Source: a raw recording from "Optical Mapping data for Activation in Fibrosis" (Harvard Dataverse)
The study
Voltage-dye optical mapping of paced atria from 7 animals (3 control, 4 with a history of persistent atrial fibrillation), each paced from four sites, to record electrical activation in the two groups.

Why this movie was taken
It is the control animal G19011 recording paced from the 'bottom' electrode (AV-groove side; may not match the screen side). It shows the left atrial roof epicardium of an isolated, perfused goat heart, with di-4-ANEPPS dye and blebbistatin to suppress contraction. Left: raw fluorescence. Right: same field, -dF/F against the first 40 ms, black -0.5% to white 4.7%, brighter = depolarised, lightly smoothed. Field 17 x 17 mm; 500 frames, 1.98 ms each (6 camera frames averaged), covering 4.837-5.827 s of a 6 s recording. Pacing was an S1 train every 500-600 ms, then one premature S2. Exact stimulus times are not given; analysis windows from movie start are 63-163 ms (last S1 beat) and 293-383 ms (S2 beat; listed coupling 240 ms, unverified). Drift and motion are uncorrected and dim areas noisy; in this animal, jumps and a ring around a bright spot are probably glare or motion artefacts.

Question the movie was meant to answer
When, where and in what direction does depolarisation appear across the field after the regular and premature beats, and how does it recover?

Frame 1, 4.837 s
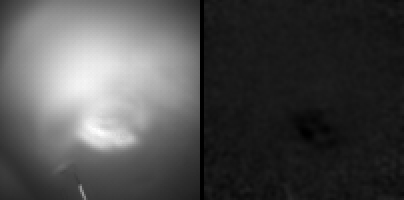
The left atrial roof is a thin sheet of cardiac muscle whose myocytes are joined by gap junctions, so one cell's depolarisation supplies the current that excites the next. Normally sodium channels drive the fast upstroke, calcium current sustains the plateau and potassium currents restore rest. Conduction is generally faster along fibres than across them, and collagen between bundles can slow or divert it. Here di-4-ANEPPS in the membranes reports voltage as a fall in fluorescence, inverted in the map, while blebbistatin uncouples contraction from excitation. The electrode on the AV-groove side will deliver the last regular beat and then a premature one, testing how this control atrium conducts when it has had ample time to recover and when it has had little.

For now the muscle appears to be in diastole, polarised and excitable between paced beats: the map is almost uniformly near baseline, with no wavefront. Because the baseline is taken from these first 40 ms, the flatness shows that voltage is steady rather than measuring resting potential, but the S1 window opening at 63 ms fits a quiescent interval. The darker patch overlies the glaring bright spot, so it is probably glare or slight motion rather than local hyperpolarisation.

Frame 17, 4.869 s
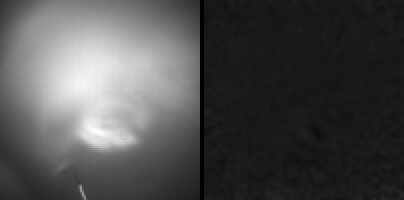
The atrial muscle stays in diastole, with no propagated depolarisation in view: the map remains near baseline from one side of the roof to the other, with no upstroke or moving front. In resting atrial myocytes, inward-rectifier potassium current normally holds the membrane negative while sodium channels recover from inactivation, so this muscle is probably fully excitable and waiting for current from activated neighbours. The whole interval lies inside the baseline period, so it can show steadiness but not the absolute resting voltage.

The only change is that the dark patch over the bright spot shrinks and fades over about 30 ms. Taken as voltage, that would be a slow local depolarisation, which working atrial muscle does not normally produce at rest. It stays put and recruits no neighbouring tissue, which supports the earlier reading of glare or slight motion, perhaps the surface still settling after the preceding beat.

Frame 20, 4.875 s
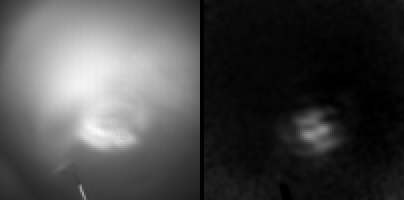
The atrial sheet probably remains polarised and unexcited, because the sudden change here does not behave like a paced beat. Within about 6 ms, an apparent depolarisation rises over the glaring spot while most of the surrounding muscle drops slightly below baseline and the strip near the lower edge stays a little lighter.

A true activation front would move outward as each group of myocytes passed sodium current through gap junctions to the next. This signal instead strengthens in place, keeps its banded internal pattern and recruits no neighbouring tissue. Nor is there a plausible way for nearly the whole roof to hyperpolarise together within a few milliseconds, and the thin wire-like object, which is not muscle, darkens at the same time.

A small jump in illumination or surface position is therefore more likely. Because it falls inside the 40 ms averaged as baseline, it also makes the earlier frames over the glare look too dark, so the fading patch there needs no electrical cause. A focal breakthrough hidden beneath the glare cannot be strictly excluded, but it would be expected to spread into this presumably excitable muscle over the next few milliseconds.

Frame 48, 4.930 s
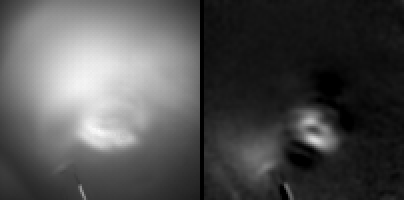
The first convincing depolarisation is now starting in the muscle beside the thin wire-like object, and it is probably the last S1 beat. The tissue there is still at baseline at 4.920 s. By 4.930 s a diffuse patch several millimetres wide has depolarised, while the far side of the roof remains near rest. Sodium channels are probably opening in these myocytes, with current passing through gap junctions to their neighbours. The soft edge fits cells caught at different stages of the upstroke, blurred by light scattered from deeper layers. The patch could mark capture near the electrode or a wave arriving from outside the field or below the surface. Its direction is not yet readable.

The ring over the glare recruited no neighbouring muscle for 55 ms, making the hidden breakthrough considered earlier unlikely. Its adjoining dark patches, and the paired light and dark edges along the wire, instead suggest slight movement.

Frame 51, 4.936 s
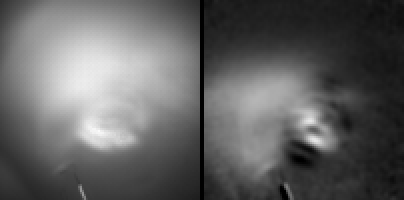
The S1 wave is now crossing the atrial roof, and its direction can be read. From the muscle beside the wire-like object, depolarisation has moved toward the opposite edge and along the near side of the glare. Its edge advances about 5-7 mm in 6 ms, an apparent speed near 1 m/s. That is plausible for well-coupled, recovered atrium (human atria average about 0.9 m/s; PMC8231908), but rough, because the edge is blurred and the flank near the entry site lights up almost together, faster than the front further on. Some activation may therefore be rising from deeper muscle.

Myocytes behind the edge keep brightening while those ahead begin to rise, as expected when depolarised cells pass current to neighbours whose sodium channels then open. The brightest band need not be the most depolarised, since dye signal varies locally.

Beyond the glare, most muscle is still near rest, perhaps because fibre direction favours the other path. The dark patch bordering the ring is filling in, consistent with real depolarisation adding to the movement artefact.

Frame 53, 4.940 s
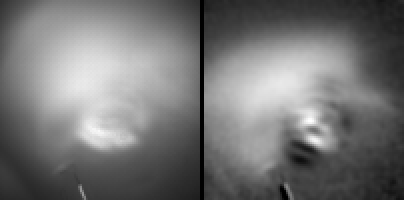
The S1 wave is sweeping on across the roof and has now rounded the glare, so the muscle beyond it was only a few milliseconds late, not blocked. The main front advances a further 3 mm or so in 4 ms, roughly 0.8-0.9 m/s. That is a little slower than the first stretch, where near-simultaneous activation probably inflated the figure, and fits well-coupled muscle with recovered sodium channels.

Myocytes beside the wire brighten only slightly, so their upstroke is probably nearly complete, while those just behind the front are still rising steeply. Only the far edge and the corner ahead of the front remain near rest.

Past the glare, a narrow tongue of depolarisation extends to the field's side. It may follow a faster bundle, or be the bright margin of a broader front, because the muscle on its near side is lightening at about the same time. That lightening is weak and has no clear edge, which suggests low local dye signal, activation arriving partly from depth, or scattered light.

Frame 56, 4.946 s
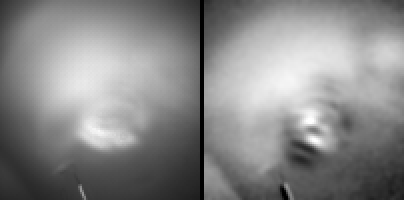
The S1 wave has now reached most of the roof, and its last stretch is smoother than it looks. The main front has run on to the opposite edge, leaving only the outermost margins dim. Beyond its flank, a rounded patch of muscle near the field's side rises steeply at about 4.942 s and within 4 ms outshines the strip separating it from the main wave. It looks like an island, but the muscle depolarises in sequence: the main wave's flank first, then the strip at about 4.940 s, then the patch some 2 ms later, with no early spot. That is one front passing current from cell to cell through muscle with a weaker optical signal and then a stronger one, rather than a deeper bundle surfacing ahead of the wave. The narrow tongue past the glare has merged into this broader activation, so a separate fast bundle there is now less certain.

In the corner beyond the wire, tissue behind a sharp border rises almost together, more than 10 ms after the muscle beside the wire. The border matches an edge in the raw image, so this is probably a separate fold or neighbouring structure reached by a longer path.

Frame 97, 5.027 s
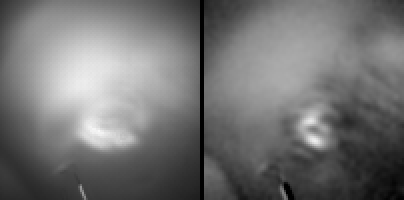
The atrial roof is now repolarising. The signal changes little until about 4.960 s, then fades steadily across the roof with no sharp edge. Upstrokes spread by local current, but each myocyte recovers on its own schedule as calcium current wanes and potassium currents grow, smoothed by coupling. By 5.027 s, roughly 90 ms after activation, the main area has lost about 30% of its signal, so recovery is incomplete. Muscle near the wire, activated first, has lost about 40%, but so have the corner fold and the far corner, which were activated last. Recovery is therefore not simply following activation order, though drift could contribute.

The rounded patch still outshines the strip beside it throughout the decline, by a nearly constant proportion. A lasting difference fits uneven optical signal in muscle following the same voltage course.

Oblique streaks emerge beyond the glare from about 4.988 s. They stay fixed and probably mark textured surface shifting, perhaps from residual contraction despite blebbistatin. They may follow fibre bundles, and they make local recovery times there unreliable.

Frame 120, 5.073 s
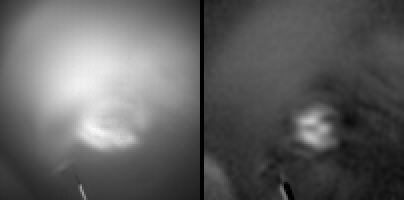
The atrial roof is moving through late repolarisation. Potassium currents, increasingly including the inward rectifier, are probably pulling the myocytes back toward rest. The main area loses more than half of its remaining signal in 46 ms, fading smoothly and almost together, as expected when gap junctions even out differences in recovery between neighbours. Some signal remains about 135 ms after activation, so recovery still looks incomplete, though uncorrected drift prevents a firm duration. As the membrane repolarises, sodium channels should be recovering from inactivation, which will determine how well this muscle conducts S2.

Muscle near the wire keeps about 30% of its peak signal, against about 35% in the main area and over 40% at the far edge and in the corner fold, loosely matching activation order. The muscle beyond the glare breaks the pattern: it was activated some 11 ms after the wire side yet has recovered at least as far, although the streaks there make this doubtful. The rounded patch has almost blended into its surroundings, and contrast that shrinks in proportion to voltage further favours uneven dye signal. The oblique streaks fade too, supporting slight beat-linked motion, probably residual contraction relaxing. The ring over the glare persists and does not follow this recovery, so it is not reporting voltage reliably.

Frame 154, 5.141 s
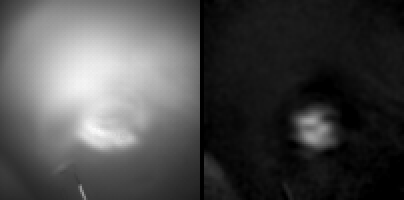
The atrial roof has essentially completed S1 repolarisation and is back in a brief diastole, with no premature wave yet in view. The main area fades quickly until about 5.107 s, then more slowly, settling near baseline by about 5.13 s, some 190-200 ms after activation. Such a tapering tail is expected as inward-rectifier potassium current takes over and the membrane nears the potassium equilibrium potential, though drift makes the end point approximate. The corner fold is still slightly light, but it was equally light just before S1, so this is probably a baseline offset rather than late recovery.

Most sodium channels have probably recovered, but those closed only recently may not have fully done so. S2 could therefore meet muscle that is excitable yet slightly slower to conduct.

The paired edges along the wire and the oblique streaks almost vanish as the muscle recovers, strengthening the case for residual contraction now relaxing. The ring dims only modestly while its dark border deepens, so that border is probably persistent displacement or glare, not hyperpolarisation.

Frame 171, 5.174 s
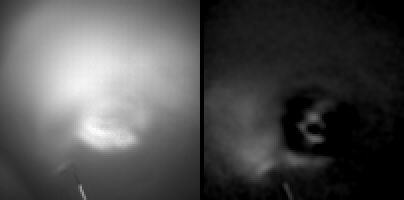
The premature beat is now entering the rested roof. At 5.168 s the muscle beside the wire and along the neighbouring flank is still near baseline; by 5.174 s a diffuse area several millimetres across has begun to depolarise, strongest nearest the wire. It starts in roughly the same region as S1 about 240 ms later, matching the listed coupling and suggesting a similar entry path. Local repolarisation had settled some 40 ms earlier, so enough sodium channels had evidently recovered to support another wave. The soft edge and modest signal fit cells early in their upstroke, with scattered light or deeper activation blurring the front; its direction and any slowing cannot yet be judged.

Just before this, between 5.162 and 5.168 s, the glare abruptly inverts, the corner fold darkens and streaks appear beside the wire and glare. A similar jump preceded S1 by about 55 ms rather than a few, so its varying lead favours movement or illumination over activation.

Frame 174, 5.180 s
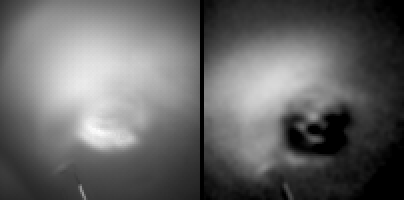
The premature wave is now crossing the atrial roof along much the same route as S1, from the muscle near the wire toward the opposite edge and along the near flank of the glare. The front advances roughly 9 mm in 6 ms. That apparent 1.5 m/s is probably inflated, because the flank near the entry site again lights up almost together, as it did in S1; along the clearer front on the roof the speed is about 1 m/s. Either way, S2 is no slower here than S1. Sodium channels have probably recovered enough, and coupling is strong enough, for this control muscle to conduct normally. A small delay within a single group of cells could still be lost in the blurred edge, and capture delay cannot be measured without stimulus times.

Myocytes behind the front continue their upstroke and form a broad, oblique depolarised band. The muscle beyond the glare begins to lighten only by 5.180 s, suggesting that the wave is starting to round it, while the far margins and corner fold remain near rest. The glare's dark border fills in on the side facing the front, where real depolarisation is probably offsetting the artefact.

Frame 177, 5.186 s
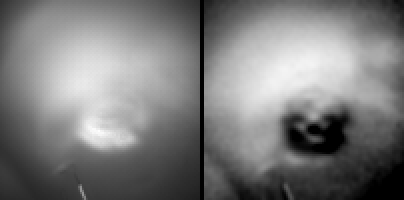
The premature wave is now taking over most of the roof, repeating S1's route and order. The main front runs on toward the opposite edge. A tongue of depolarisation extends past the glare from 5.182 s, and the rounded patch near the field's side and the corner fold begin to rise at about 5.184 s. The beats are about 244 ms apart beside the wire and 241-242 ms apart at the patch and the far side, so S2 crosses the roof 2-3 ms faster than S1, if the entry times are not distorted by the nearby artefact. No slowing has built up along the way, strengthening the case that sodium channels and coupling support normal conduction.

The main wave's flank seems to stop at a fixed border from 5.182 s while muscle beyond it brightens. Activation nevertheless runs smoothly across that border, the strip and the patch, each firing a millisecond or two after the one before, so there is no block or local delay. The border probably marks a change in dye signal, depth or fibre direction. The patch has just drawn level with the intervening strip, and firing after the strip in both beats argues against a deep bundle surfacing there early.

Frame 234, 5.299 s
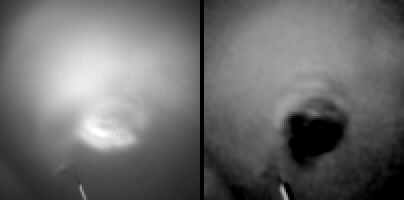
The S2 wave finished taking over the roof soon after 5.186 s, with the rounded patch and corner fold brightening further in the next few milliseconds. The atrial roof has since been repolarising. Decline is modest until about 5.242 s, then quicker, smooth and without a moving edge, as expected when calcium current wanes and potassium currents grow across coupled myocytes. Roughly 120 ms after activation, the main area still holds about 60% of its signal, against a little under half at the same point in S1. A premature action potential is often shorter than a regular one; no shortening appears here, and recovery looks slightly later if anything, but baseline shifts prevent a reliable comparison.

Arcs around the glare appear abruptly at about 5.265 s, the wire's paired edges sharpen, and the far corner beyond the glare lightens while most muscle, after a tiny shared rise, goes on fading. That is probably surface movement or lighting, not re-excitation. The corner fold is fading earlier than the main area although it was activated later, and in S1 too its early fall was the faster, so recovery is not simply following activation order. The rounded patch blends in again, as after S1, favouring uneven dye signal.

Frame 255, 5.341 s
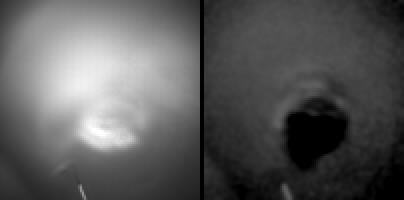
The atrial roof is in late repolarisation after S2, with potassium currents probably outweighing the waning calcium current and the inward rectifier taking over as the membrane nears rest. The main area loses more than half of its remaining signal in 42 ms. The fall is steeper in the first half and then tapers, with no travelling edge, as expected when coupled myocytes recover almost together. A weak signal remains about 160 ms after activation, so recovery looks incomplete and S2 still shows no clear shortening, although an offset from the earlier baseline jumps could mimic residual depolarisation.

Muscle near the wire is closer to baseline than the main area, as after S1, but the late-activated corner fold and far corner are closer still. With shifting baselines, this gives no support to recovery in activation order. The wire's dark flank disappears as voltage falls, which fits residual contraction relaxing. The glare's arcs persist and its dark core deepens, so it remains artefact. No new wavefront appears, so there is no sign of re-entry or an extra beat.

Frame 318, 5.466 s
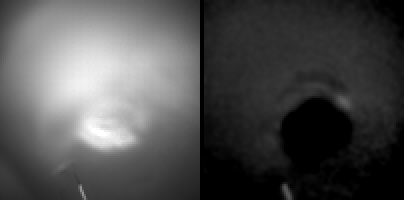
The atrial roof has finished recovering from S2 and is in diastole, the inward rectifier probably holding the myocytes near rest. The main area fades until about 5.40 s, then stays almost flat to 5.466 s at a level slightly above baseline. That unchanging residue is probably an offset from the earlier jumps rather than lingering depolarisation, so part of the weak signal at 5.341 s was too.

Recovery thus ends roughly 200-220 ms after activation, similar to S1, with no clear shortening. However, the fall briefly quickens again between about 5.370 and 5.383 s, just as the glare's dark core abruptly expands. A repolarisation tail should be slowing by then, so movement or lighting probably contributes to this step and makes the end point uncertain.

The corner fold and the muscle near the wire sink below baseline, more likely through drift than hyperpolarisation. No wavefront returns in the nearly 300 ms after S2 entered, so the premature beat triggered no visible re-entry here.

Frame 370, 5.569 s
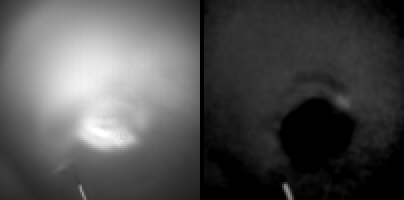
The atrial roof stays in diastole, with no wavefront anywhere in the nearly 400 ms since S2 entered. The main area holds the same faint residue for another 100 ms. True late repolarisation would keep decaying, so this strengthens the reading of a baseline offset in muscle already at rest. Inward-rectifier current is probably clamping the myocytes near the potassium equilibrium potential, and their sodium channels should now be well recovered.

The muscle is therefore probably excitable but receives no visible trigger. There is no extra beat, no re-entry and no slow diastolic rise across the roof that would suggest an afterdepolarisation, although a very small one could be lost in drift.

The corner fold lightens faintly and unevenly from about 5.52 s, most near 5.54 s, and partly fades again, while a dark strip remains between it and the roof. It recruits no neighbours, so this is probably drift or slight movement, and supports the earlier view that its dip below baseline was not hyperpolarisation.

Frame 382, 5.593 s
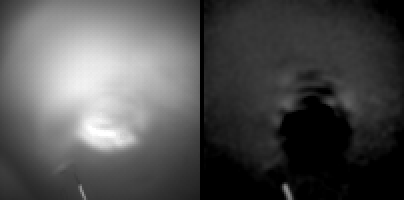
The atrial muscle almost certainly stays at rest, because the brief lightening that covers nearly the whole roof does not behave like an action potential. It rises between 5.569 and 5.577 s, holds until about 5.589 s and is back near its earlier level by 5.593 s. Both paced waves entered beside the wire, took more than 10 ms to cross and needed about 200 ms to recover. Here both sides of the roof rise together, with no front, and "recover" within about 4 ms, far faster than potassium currents could repolarise myocytes.

The wire, which is not muscle, lightens at the same time and the glare's outline changes shape, so a brief shift in lighting or surface position is the likely cause. A small voltage change beneath it cannot be excluded, but no wave follows.

The corner fold is dark again, supporting the view that its earlier lightening was not electrical. The main area's return to nearly the same faint residue fits a baseline offset over resting muscle.

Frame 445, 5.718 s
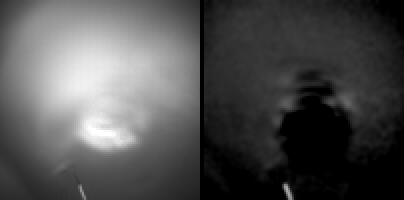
The atrial roof stays at rest, with no wavefront, extra beat or sign of re-entry by 5.718 s, about 545 ms after S2 entered. That is more than twice the S1-S2 interval and well beyond the roughly 200 ms recovery, so sodium channels are probably fully available and the muscle is quiet for want of a trigger. No paced beat at the regular S1 interval follows within the time seen, as expected if S2 ended the train. Nor does any natural pacemaker beat reach the roof; a sinus node, if still connected, may be slower than this or briefly suppressed by the pacing.

The residue over the main area only wavers slightly, lightest near 5.615 s and a little dimmer at the end, nearly together across the roof. This fits drift over resting muscle. The lighter spot beside the glare stays fixed and recruits no neighbours, so it is probably displaced glare rather than a depolarised focus.

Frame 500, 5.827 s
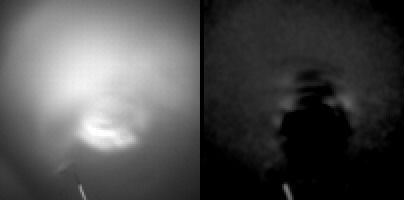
The atrial roof stays at rest to the end of the recording, about 650 ms after S2 entered, with no wavefront, extra beat or re-entry. This now exceeds the whole 500-600 ms range of regular pacing intervals, so the quiet fits a train that ended with S2 more firmly than before. The inward rectifier is probably still holding the myocytes near the potassium equilibrium potential.

The main area's residue dims only slightly and nearly together, and the spot beside the glare stays fixed. Recovery ended hundreds of milliseconds ago, so this is probably drift rather than repolarisation. Bleaching alone would lighten the map, so slow movement or lighting is likelier.

Over the movie, both beats entered beside the wire and crossed toward the opposite edge at about 1 m/s, recovering within about 200 ms. In this control muscle, prematurity caused no visible block or slowing, though blur and drift could hide small local changes.

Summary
The left atrial roof is a sheet of myocytes joined by gap junctions: depolarised cells supply current that opens sodium channels in their neighbours, and potassium currents later restore rest. The muscle began in diastole at 4.837 s. The last S1 wave arose beside the wire-like object at about 4.926 s, rounded the glare and reached the opposite edge and far corner by about 4.944 s. Repolarisation then proceeded smoothly with no travelling edge, ending near 5.13 s. After about 40 ms of rest, S2 entered the same region at about 5.17 s, 241-244 ms after S1, and repeated the route and order. It had taken most of the roof by 5.186 s and recovered by about 5.40 s, though a baseline step blurs that end point. The muscle then stayed quiet to 5.827 s, with no re-entry or extra beat. The ionic steps are inferred from other work; the dye shows only relative voltage, and signals at the glare are unreliable.

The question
The movie answers this partly. It answers timing and direction well: both beats entered beside the wire and spread to the opposite edge and, past the glare, to the field's side at about 1 m/s, close to the 0.9 m/s average in human atria (PMC8231908). From the wire to the far corner, half-rise took about 16 ms in S1 (4.927-4.944 s) and 13-14 ms in S2 (5.172-5.185 s). The muscle beyond the glare followed the wire side by about 11 ms and the corner fold by 12-14 ms. Prematurity caused no visible block or slowing. Recovery is answered less clearly: both beats faded nearly together over about 200 ms. In S1, half-recovery ran from about 5.04 s near the wire to 5.06 s at the opposite edge, but muscle beyond the glare, activated later, recovered as early, and drift and jumps prevent exact durations or a reliable order. The glare hides local activation, capture delay cannot be measured without stimulus times, and one control recording cannot address fibrillation.

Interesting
A rounded patch of muscle near the field's side came to outshine the strip before it in both beats (by about 4.946 and 5.192 s), like an island. Yet it fired about 2 ms after that strip each time, in smooth sequence, and its contrast shrank in proportion to voltage. One front crossing muscle of uneven optical signal is likelier than a deep breakthrough (fairly high confidence). Pacing from other sites and endocardial mapping would test this.

S2 crossed no slower than S1 after only about 40 ms of rest, which suggests ample sodium channel recovery and coupling (moderate confidence). Its recovery was not shorter and looked some 5-15 ms later at the half-way point, but baseline jumps could cause that (low confidence). Progressively shorter S2 intervals with ratiometric dye or microelectrodes would show where slowing and shortening begin.

Paired edges along the wire appeared in both beats: the wire shifted sideways by roughly 15 µm, most about 95 ms after each wave, then returned as the muscle repolarised. Oblique streaks followed a similar course after S1. This suggests some contraction survives blebbistatin (moderate confidence for movement, lower for its cause). Motion tracking with fiducial markers, or a higher blebbistatin dose, would test it.

